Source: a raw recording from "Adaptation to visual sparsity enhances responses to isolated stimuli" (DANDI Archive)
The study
The authors image genetically targeted motion-vision neurons in the optic lobe of living, head-fixed fruit flies by two-photon microscopy while the fly views light and dark patterns. They ask how these neurons adapt to stimulus sparsity, that is, whether contrast changes are rare and isolated or dense.

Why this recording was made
It is one of many, covering several cell types. Here Tm3 neurons, medulla cells of the ON (brightening) pathway, express GCaMP6f (brighter = more calcium) in a living female, 2-7 days old. One optic-lobe plane is shown. Top: fluorescence. Bottom: difference from each pixel's clip median (grey none, white brighter, black dimmer). The clip is one minute (0 to 59.69 s, 195 frames), starting 2.8 min into a 15 min recording; 4 raw frames are averaged per frame, at a stated 13 raw frames/s (the file also carries a conflicting rate of 3). Background was subtracted and the image smoothed, so brief events are blurred. Spatial scale, stimuli and stimulus times are not recorded. Speckle is photon noise; paired black and white edges may be tissue motion; faint stripes may be stray stimulus light. The clip was not chosen for its content and may be uneventful.

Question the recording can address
Does Tm3 calcium signal change during this minute, and if so where, when and in which direction?

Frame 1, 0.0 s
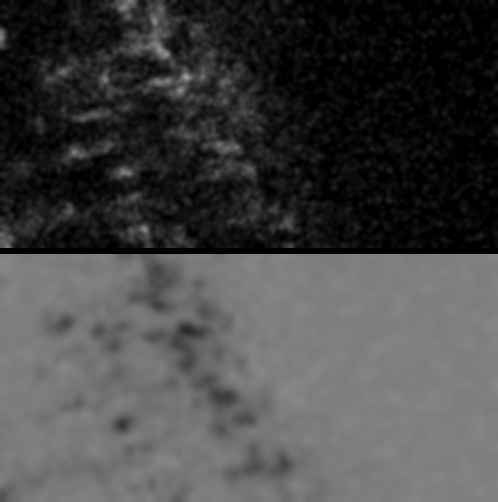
Tm3 neurons carry brightening signals through the fly's ON motion pathway. Other work shows that photoreceptors drive the lamina neuron L1, whose glutamate inhibits its targets, so when light rises and L1 hyperpolarizes, Tm3 is released from inhibition and depolarizes; GABA-mediated inhibition also contributes, and removing the glutamate receptor from single cell types does not abolish ON responses [PMC6845231]. Calcium then enters its terminals, and Tm3 excites the direction-selective T4 cells in the proximal medulla, putatively with acetylcholine [PMC5435463]; its axon continues to the lobula. Tm3 repeats across the retinotopic columns, though each cell draws on more than one column [PMC6338461], so each patch of neuropil reports roughly one patch of visual space. The experiment asks how rare versus dense contrast changes alter these responses.

GCaMP6f here picks out short, roughly parallel processes beside an oblique band of patchy arbors, probably neurites in neighbouring columns and one synaptic layer, though the plane does not identify the layer. The tissue beyond that band is essentially unlabelled.

The Tm3 arbors start the minute roughly 40% below their typical calcium level: the difference signal is negative in discrete patches, strongest along the oblique band, and near zero in the unlabelled tissue. With no matching positive edges, sideways tissue motion is an unlikely cause, but a slight focus shift could also dim them. Probably these cells are between ON responses or being held down by darkness; the unrecorded stimulus leaves this open.

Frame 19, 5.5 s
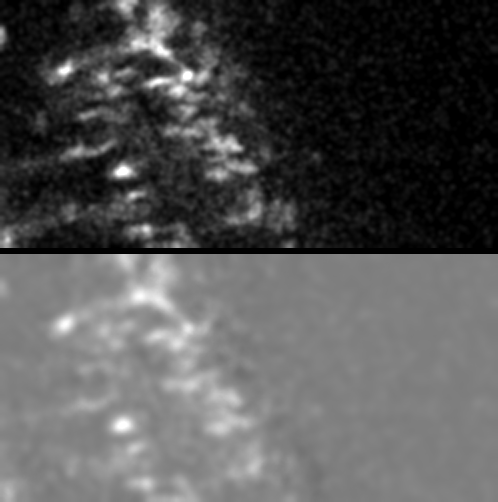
Tm3 calcium drops to a floor and then recovers in a stagger before a strong ON-like response. GCaMP6f nearly vanishes from the arbors at about 0.9 s, some 75% below median. By 1.5 s most parallel processes and much of the band are at or above median, but the far end of the band rises clearly only at 2.5 s. Calcium dips near 3.1 s and again near 4.6 s, with modest rises between, then climbs strongly by 5.5 s in both the processes and most of the oblique band. Swings within a second are within GCaMP6f's known speed.

If stimulus-driven, the rises would follow brightening, as L1 stops inhibiting Tm3 and calcium channels open; the troughs would follow darkening, when L1 glutamate holds Tm3 down. Each rise would then mark stronger cholinergic drive to T4.

The arbors do not rise equally: the band's outer margin recovers by 1.8 s but is flat or slightly dim at 5.5 s. Columns may see different light histories, or compartments may differ in delay. A focus shift could add to the mismatch, so the stimulus link stays unproven.

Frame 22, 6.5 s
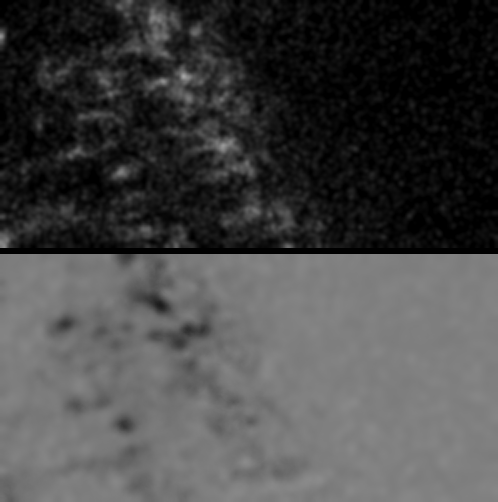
Tm3 calcium falls from well above to below its median within about a second, and again not everywhere at once. At 5.8 s the parallel processes are already dimming, while the band's outer margin, flat at 5.5 s, now joins in and arbors further along the band reach their strongest signal, about twice their median. By 6.2 s the early responders are below median while the late group stays above, and by 6.5 s most arbors are dim.

A bright feature crossing the retinotopic columns could produce the order along the band. The lag between processes and outer margin may instead reflect different compartments or layers, and a focus shift could mimic either.

The fall probably means that Tm3's calcium channels close as its drive ends or L1's glutamate returns, while pumps clear calcium; drive to T4 would then weaken. This speed fits GCaMP6f decay.

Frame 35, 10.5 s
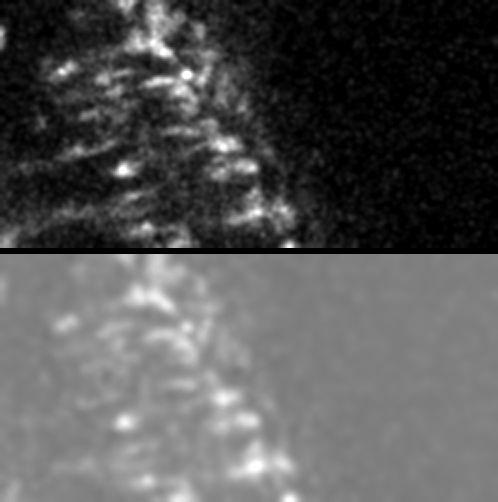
Tm3 neurons now cycle repeatedly between low and high calcium, as repeated light-dark changes would drive them. Most arbors are dim at 7.1 s, bright at 7.7 s, dim at 8.6 s, moderately bright at 9.2 s, dim at 9.8 s and strongly bright at 10.5 s. In each trough the same arbors stay faintly visible in place and no new neurites appear, which weakens the focus-shift explanation without excluding it.

The rises differ in place. Arbors farther along the band dominate at 7.7 s; at 9.2 s one of these and the outer margin lead while the parallel processes stay near median; by 10.5 s the processes and most of the band are high, the margin less so. Columns or layers are therefore probably caught at different phases, consistent with the earlier stagger.

The last rise is the broadest, so no progressive adaptation shows here. Probably L1's glutamate is repeatedly withdrawn and restored, sending T4 pulsed excitation.

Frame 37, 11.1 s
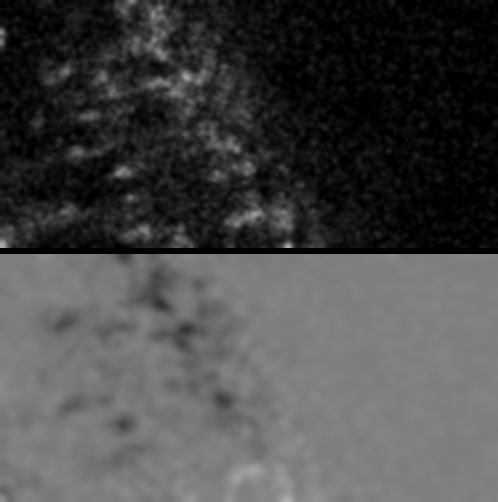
Tm3 neurons are ending the broad ON-like response of 10.5 s, and their calcium falls in sequence. By 10.8 s most parallel processes and much of the band are back near median, while the arbors at the far end of the band stay clearly above it, with a faint excess along the outer margin. By 11.1 s most arbors are below median, but that far end has only come down to slightly above it. This repeats the order of the 5.8–6.5 s fall, which strengthens the idea that these columns see the light change later, or that their calcium clears more slowly.

Probably L1's glutamate again closes off Tm3's drive, pumps clear calcium within a few hundred milliseconds, and excitation of T4 weakens. However, the far-end excess is now a rim around a near-median centre, as slight defocus or movement could produce, so this lingering calcium is less certain than the general fall.

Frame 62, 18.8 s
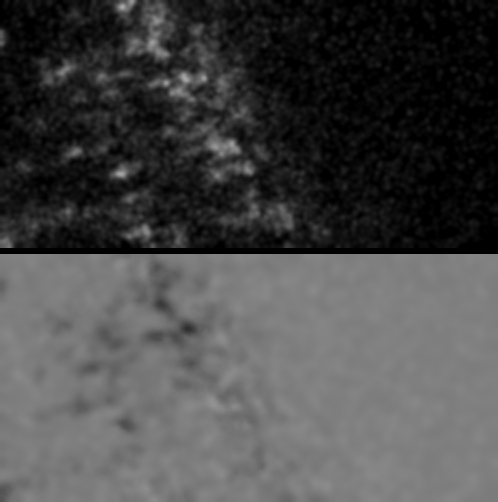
Tm3 neurons pass through a deep, shared calcium trough, then fire a strong staggered response and keep cycling. By 12.3 s the far-end excess of 11.1 s has gone, and from 12.9 to 13.5 s the parallel processes and the whole band nearly lose GCaMP6f signal, much as at 0.9 s. Tm3 therefore probably holds some calcium between ON responses, which stronger or longer darkness could remove as L1 glutamate closes its channels. The same arbors stay faintly visible in place without blurring, so focus loss is an unlikely cause.

Some processes stir first, at 13.8 s. By 14.2 s the processes and much of the band are about 30–50% above median while the outer margin is still low; by 14.5 s the far end is more than twice its median and the margin high, as the processes ease. At 14.8 s only these outer parts remain raised. This repeats the inner-before-outer order of 5.5–6.2 s, so it probably reflects a real delay between columns or compartments.

Calcium falls again to about 60% below median at 15.7 s, stays raised from about 16.3 to 17.2 s, dips at 17.8 s, rises at 18.2 s with the outer parts later, and is mildly low at 18.8 s. Drive to T4 has probably pulsed with it.

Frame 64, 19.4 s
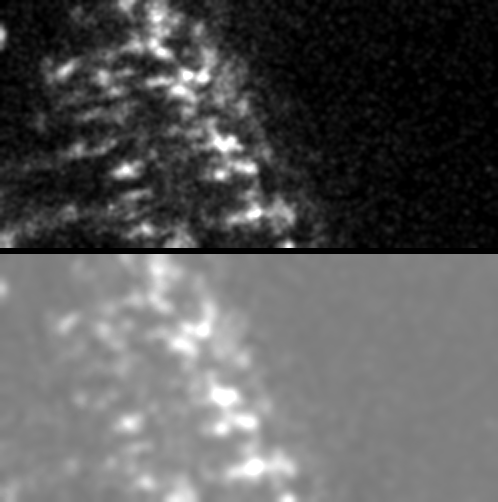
Tm3 neurons mount another strong ON-like response, and the rise runs inward to outward. From slightly below median at 18.8 s, calcium climbs first, at 19.1 s, in the parallel processes and the band's inner edge, while the outer margin dips below its median. By 19.4 s the band's arbors, including the far end, are strongly bright and the margin is above median; several processes have levelled off or eased.

This repeats the order seen at 5.5–5.8 s, so the lag is probably not chance. If the processes run along columns, as their parallel layout suggests, part of the delay lies along the column rather than across visual space, favouring compartments or layers with different inputs or calcium handling over a moving feature alone. The brief opposite changes at 19.1 s could also come from a small focus shift.

Probably L1's glutamate has been withdrawn again, renewing drive to T4. Such a large response shows Tm3 has not been silenced by adaptation.

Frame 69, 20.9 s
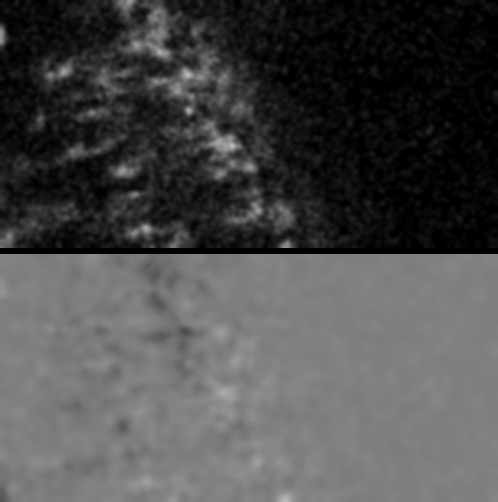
Tm3 neurons lose most of their strong response quickly, but then hold a weaker calcium elevation instead of dropping straight into a trough. From 19.4 to 19.7 s the parallel processes and the inner band fall close to median, while mid-band and especially the far-end arbors stay clearly above it. At 20.0 s several processes and inner-band arbors rise again modestly as the far end eases, and a mid-band arbor stands out at 20.3–20.6 s. By 20.9 s the processes and inner band are slightly below median, with the outer margin still faintly above.

This repeats the inner-before-outer fall, supporting a consistent lag between compartments or layers, or between columns. The weak elevation could reflect partial release from L1's glutamate or a second, smaller brightening. The arbors stay in place and equally sharp through these moments, so a focus shift is not needed to explain it. Drive to T4 has probably weakened, but this dip is far shallower than at 13.5 s.

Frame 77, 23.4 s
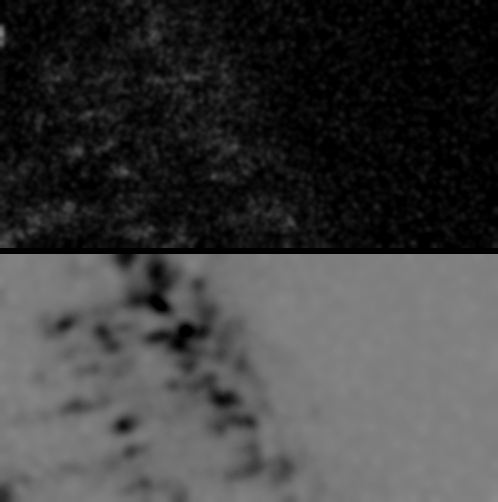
Tm3 neurons make one brief partial recovery, then slide into another deep, shared calcium trough. Most of the band dips at 21.2 s. At 21.5–21.8 s several processes are slightly above median and the band's inner edge about reaches it, but the outer margin and far end stay low. Calcium then falls stepwise through 22.2 and 22.5 s to a floor at 23.1 s, and is still there at 23.4 s with only faint arbors left in place.

This resembles the troughs at 0.9 and 13.5 s and supports a removable resting calcium level, probably because L1's glutamate in stronger or longer darkness closes Tm3's channels while pumps clear calcium. Tonic drive to T4 would then be minimal. A small spot at the field's edge falls far less than the band, arguing against a detector dropout, and the faint arbors keep their outlines, which makes focus loss unlikely too.

At 22.2 s the band is already low while a few processes remain near median. The outer parts never joined this weak rise, so its order of fall says little about the lag.

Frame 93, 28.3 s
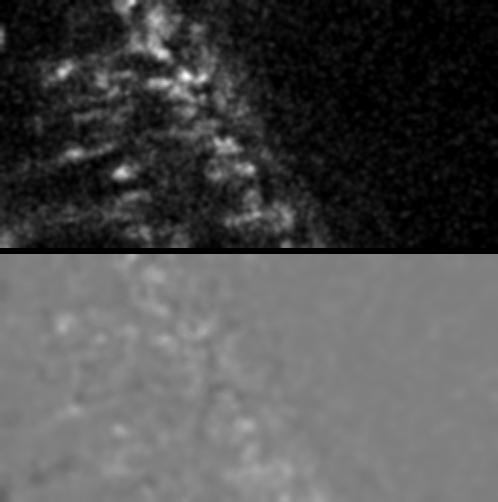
Tm3 neurons break out of the deep trough only briefly, return to it, then recover broadly. At 24.3 s several parallel processes are already near or slightly above median while most of the band is still low. By 24.6 s most of the band is back to about median, far end included. By 24.9 s the processes and inner band have slipped back to 35–50% below it, while the far end is only slightly low. This repeats the inner-before-outer order for a small response, so the lag does not require strong activation.

Calcium is back at its floor by 25.8 s and stays there without a break until 27.4 s, about 75% below median. The flat, repeatable depth suggests Tm3 has little removable calcium left, or that GCaMP6f can report no lower. The residual arbors are as sharp as usual, so this is unlikely to be focus loss. Probably L1's glutamate in sustained darkness holds the cells down, minimizing drive to T4.

The recovery starts differently: at 27.7 s the far end has already risen to about 25% below median while the rest is still deep in the trough. By 28.0 s the processes and the opposite end are at median, and at 28.3 s most arbors are at or modestly above it. Probably inhibition has lifted, and this time the outer columns or compartments moved first.

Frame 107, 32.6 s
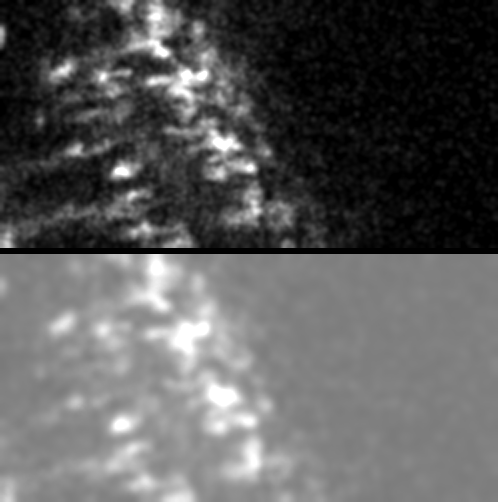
Tm3 neurons leave the trough with a series of strong ON-like responses, and the outer parts now tend to lead. Calcium is strongly raised at 28.6 s, most of all at the far end, and moderately in the inner band at 28.9 and 29.8 s. At 30.5 s the inner band and some processes are below median, but the outer margin and far end are already above it. By 30.8–31.1 s the band, far end and margin are high, the outer parts more than twice their median at 31.1 s; the processes and inner band peak at 31.4 s as the far end eases. The outer parts settle by 32.0 s, are raised again at 32.3 s while the inner band is near median, and at 32.6 s the whole band and a swelling among the processes are strongly bright.

Outer-before-inner is the opposite of the order in the first 20 s, which fits brightening reaching columns in another direction better than a fixed delay. Probably L1's glutamate is being withdrawn repeatedly again, renewing drive to T4. The first response after the long trough is not the largest: arbor signal averages 41% above median at 28.6 s, 67% at 31.4 s and 78% at 32.6 s. Simple recovery from adaptation is therefore not evident, though stimulus strength is unknown.

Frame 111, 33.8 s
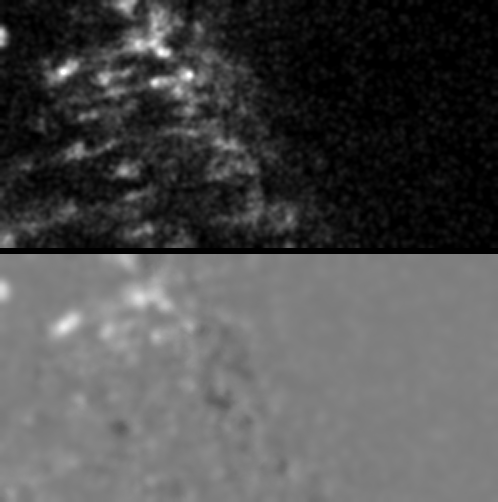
Tm3 neurons end the strong response of 32.6 s unevenly. A little under half of the excess calcium is gone by 32.9 s, and the remainder drains over the next second, leaving the average arbor near median at 33.8 s. Probably L1's glutamate cuts off Tm3's drive and pumps clear calcium, while partial drive in some columns sustains the tail, so excitation of T4 weakens unevenly.

The mid-band and outer margin dip slightly below median by 33.8 s, whereas arbors at the end of the band opposite the far end, and some neighbouring processes, stay elevated. The inner-before-outer fall of the first 20 s is therefore reversed. Because a swelling on another process also drops below median, compartment alone does not explain the pattern; columns probably differ in light history or calcium handling.

One persistent process stays bright and the field-edge spot brightens again by 33.8 s. That spot is thus active itself rather than a steady reference.

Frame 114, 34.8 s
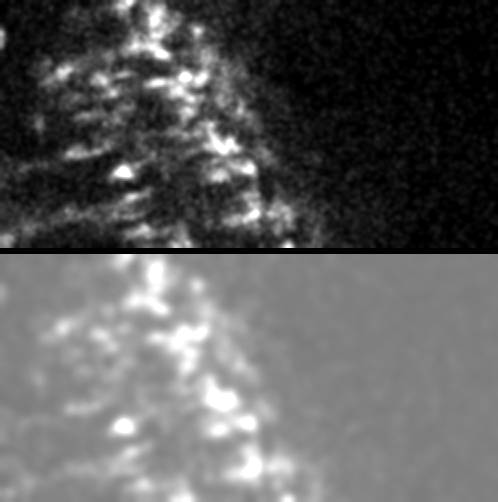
Tm3 neurons finish the slow decline, then mount a broad, strong ON-like response within about 0.6 s, this time starting from the outer parts. At 34.2 s most of the band and the process swelling are below median. By 34.5 s calcium has already risen well above median in the far-end arbors and along the outer margin, while the opposite end is still slightly low. By 34.8 s the whole band, the swelling and many processes are high, in the strongest response so far.

This reverses the inner-before-outer rise of 19.1 s, so that order is not a fixed property of Tm3 compartments. Columns receiving brightening at different times, perhaps from a moving feature whose direction varies, now fit better, although a small focus shift could contribute at 34.5 s.

Probably L1's glutamate is withdrawn again, opening Tm3's calcium channels and renewing drive to T4. The field-edge spot fades until 34.5 s and is up again at 34.8 s, so it follows the band only loosely.

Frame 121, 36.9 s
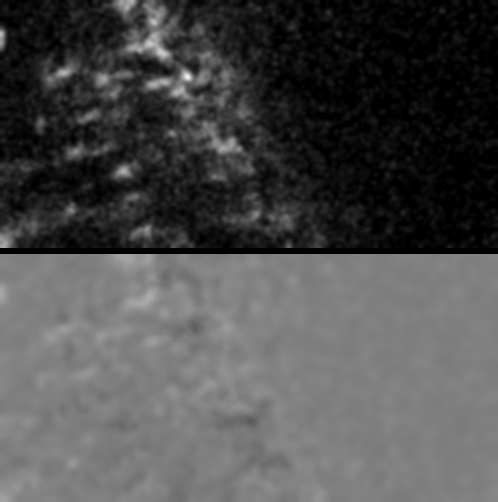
Tm3 neurons produce a second strong ON-like response before the first has cleared, so calcium stays elevated in much of the band for over a second. After the 34.8 s peak, it falls by 35.1 s. At 35.4 s most processes are down toward median, but the far end and outer margin climb again, and at 35.7 s the whole band and the process swelling follow, to about three-quarters of the first peak. About half of that excess is gone by 36.3 s. At 36.6 s the end opposite the far end and some processes stay raised while the far end is already near median, and at 36.9 s most arbors sit near median.

Probably L1's glutamate returned only briefly between two brightenings, so drive to T4 came as a closely spaced pair. The slightly smaller second peak allows mild short-term depression or a weaker brightening. The far end rises first into the second response and falls first out of it, so the outer parts lead in both phases, again arguing against the earlier compartment delay being fixed. The field-edge spot brightens further as the band falls, though their coupling has been loose.

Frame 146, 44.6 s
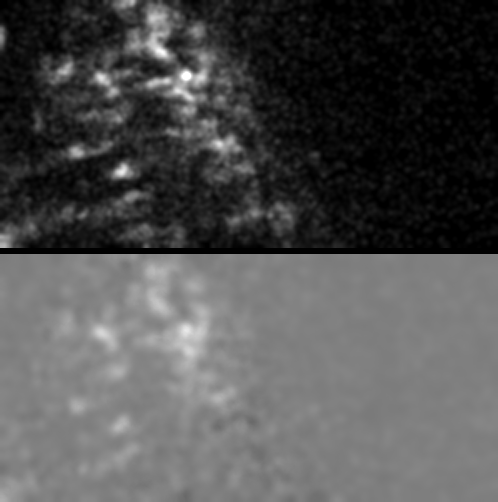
Tm3 neurons keep responding repeatedly, with the far end of the band running ahead of the opposite end so that the two are often in opposite states. At 38.2 s most arbors fall below median, but many remain visible, so this trough is shallower than the one at 23–27 s. The far end is already strongly raised at 38.5 s while the opposite end is low; the whole band and the process swelling are raised at 39.4 s and peak at 39.7 s. By 40.6 s only a modest excess remains, mainly toward the outer margin.

The processes and the opposite end are high again at 40.9–41.5 s. At 42.2 s they are still above median while the far end has dropped below it; at 43.1 s the far end is briefly the higher one. At 43.4 s the low patch lies nearer mid-band, and at 44.6 s the opposite end and the swelling are moderately raised while the far end stays near median. The split is thus a changing phase difference, not a lasting silence of one end.

Probably L1's glutamate is withdrawn in some columns before others, so T4 drive is local and sequential, as spatially structured or moving light would produce. A tilted focus shift could contribute, but would not readily keep one end ahead.

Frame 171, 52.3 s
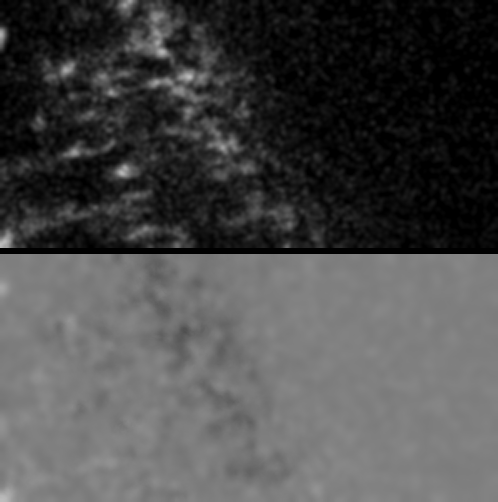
Tm3 neurons produce two strong responses shared by the whole band, about 1.5 s apart, and then settle into weaker cycling. At 45.5 s the far end and outer margin are already raised while the opposite end is slightly low; at 45.8 s calcium is strongly raised everywhere, most of all toward the far end. Calcium dips below median by 46.5–46.8 s. At 47.1 s the far end and margin are again raised alone, with the opposite end still low, and at 47.4 s the whole band follows, as strongly as before.

Both responses therefore start in the outer parts and reach the opposite end one step, about 0.3 s, later, as a light feature crossing retinotopic columns could produce. The near-equal pair gives no sign of depression at this interval.

Most arbors are near median at 48.6 s and moderately raised at 49.8–50.2 s, again far end first. The band is mildly low at 51.1 s, falls further at 51.4 s, recovers briefly at 51.7–52.0 s and is mildly low at 52.3 s, while many processes stay nearer median. Probably L1's glutamate is only partly restored, so T4 drive weakens without reaching the 23–27 s floor.

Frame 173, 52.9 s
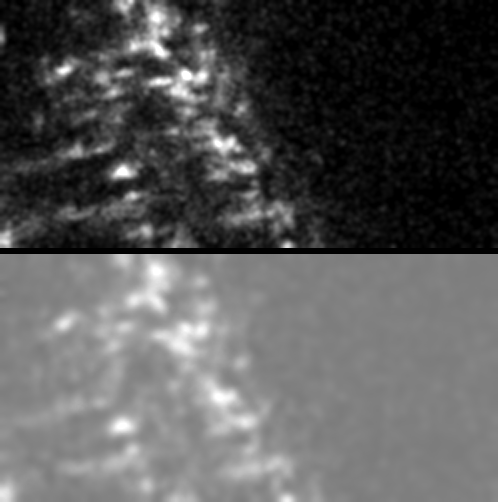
Tm3 neurons leave the mild trough for a strong ON-like response within about 0.6 s, and the rise spreads along the band. At 52.6 s calcium is highest in the far-end arbors, at more than twice median, and diffusely raised along the outer margin, while the opposite end is near or slightly below median. By 52.9 s the opposite end, mid-band and process swelling are strongly bright, and the far end and margin have already eased.

This resembles the 34.2–34.8, 45.5–45.8 and 47.1–47.4 s rises, with the same starting end. Because one end eases while the other climbs, a travelling brightening across retinotopic columns fits better than one shared step. L1's glutamate would then be withdrawn column by column, passing excitation of T4 along. The arbors stay in place and equally sharp across these two moments, so a focus shift is a poor explanation.

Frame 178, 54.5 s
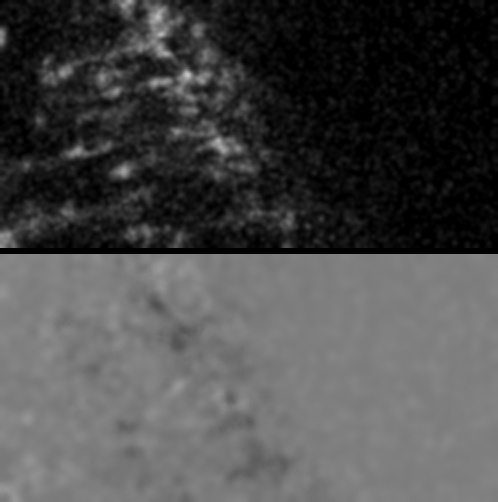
Tm3 neurons produce a second, weaker ON-like response about 0.9 s after the first, and it again passes along the band from the far end. Calcium drops from its 52.9 s peak to near median by 53.2 s. By 53.5 s the far-end and neighbouring mid-band arbors are high while the opposite end is slightly low. At 53.8 s the elevation reaches the opposite end and the process swelling brightens as the far end eases. At 54.2 s the excess remains mainly at the opposite end and in one mid-band arbor, and by 54.5 s most of the band is at or slightly below median.

This repeats the order at 52.6–52.9 s, strengthening the idea of a feature crossing retinotopic columns, with L1's glutamate withdrawn and restored in turn and T4 excited in sequence. A tilted focus shift could still contribute. The second peak is about three-quarters of the first, much as in the 34.8 and 35.7 s pair, which had the same interval. That could mean mild short-term depression, weaker brightening or a peak blurred by averaging.

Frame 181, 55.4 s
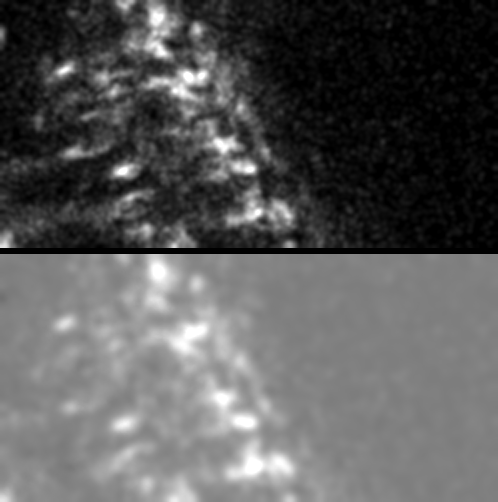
Tm3 neurons recover from the weak second response with a third, strong ON-like response about 1.6 s after it, now shared by the whole band. At 54.8 s calcium is still falling at the opposite end, in mid-band and in the process swelling, while the outer edge of the far end has just risen above median. By 55.1 s all of these are moderately raised, with the stretch between mid-band and far end lagging. By 55.4 s the whole band, swelling and outer margin are strongly bright.

The far end starts first again, as at 52.6 and 53.5 s, but it keeps climbing instead of easing as the rest joins. A broad or wide-field brightening therefore fits better here than a narrow travelling feature. Probably L1's glutamate is withdrawn across most columns, renewing T4 drive widely.

A peak this large argues against lasting depression as the reason for the weak response at 53.8 s. The margin's sharper outline means a slight focus shift could add to the rise.

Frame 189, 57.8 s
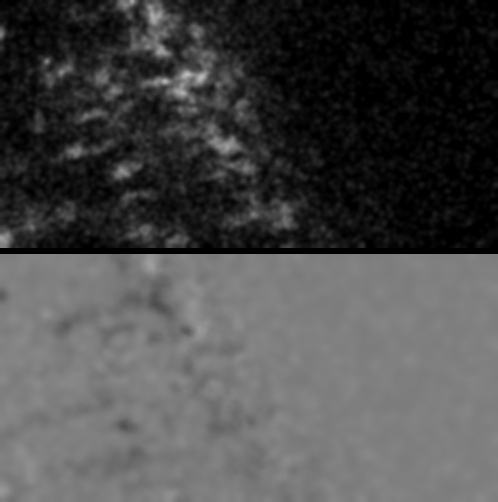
Tm3 neurons end the broad response unevenly, then make a weaker one that travels the other way. Calcium stays high across the band at 55.7 s, though the outer margin is already easing. By 56.3 s the far end is near median, while the opposite end, several processes and their swelling remain raised. By 56.6 s the opposite end and swelling are close to median, though some processes are still clearly raised.

At 56.9 s the opposite end, mid-band and swelling rise again, with little change at the far end. The far end and margin follow at 57.2 s, and by 57.5 s the excess lies mainly in mid-band and arbors toward the far end, while the swelling has faded. By 57.8 s most arbors are at or slightly below median.

This reverses the 52.6–54.5 s order, further weakening any fixed delay and fitting a feature whose direction varies. L1's glutamate would then be withdrawn and restored column by column, exciting T4 in sequence. The arbors have not measurably moved by 57.8 s, so the reversal is unlikely to be a movement effect.

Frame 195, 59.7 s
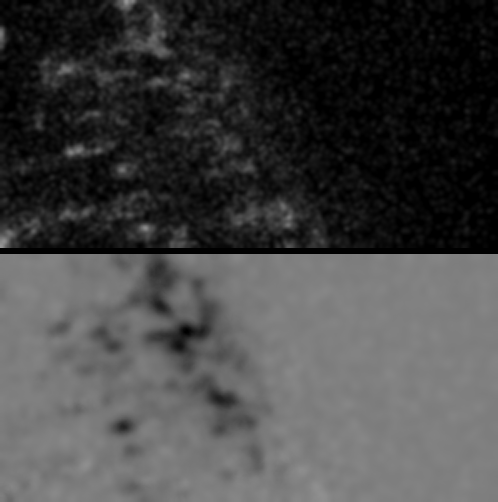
Tm3 neurons fall into another deep, shared calcium trough, then begin to recover as the minute ends. From near median at 57.8 s, the band, outer margin and process swelling are about 40–55% below it by 58.2 s, while several processes lag. The loss deepens through 58.5 s to a floor at 58.8–59.1 s, with only faint arbors left, in place and still sharp. Probably L1's glutamate, restored by darkening, closes Tm3's calcium channels while pumps remove the remaining calcium, leaving T4 little excitation from Tm3.

Recovery is barely under way at 59.4 s. By 59.7 s the far end and several processes are within about 20% of median, while the opposite end is half recovered at most, and mid-band and the swelling stay deeply low. The columns are therefore probably released unevenly, with the far end early again as at 27.7 s, though this trough is shorter. Focus loss is an unlikely cause, because the residual arbors keep their outlines.

Tm3 calcium thus changes in both directions throughout the minute, with no evident progressive weakening. Without stimulus times, this cannot establish how sparsity adapts it.

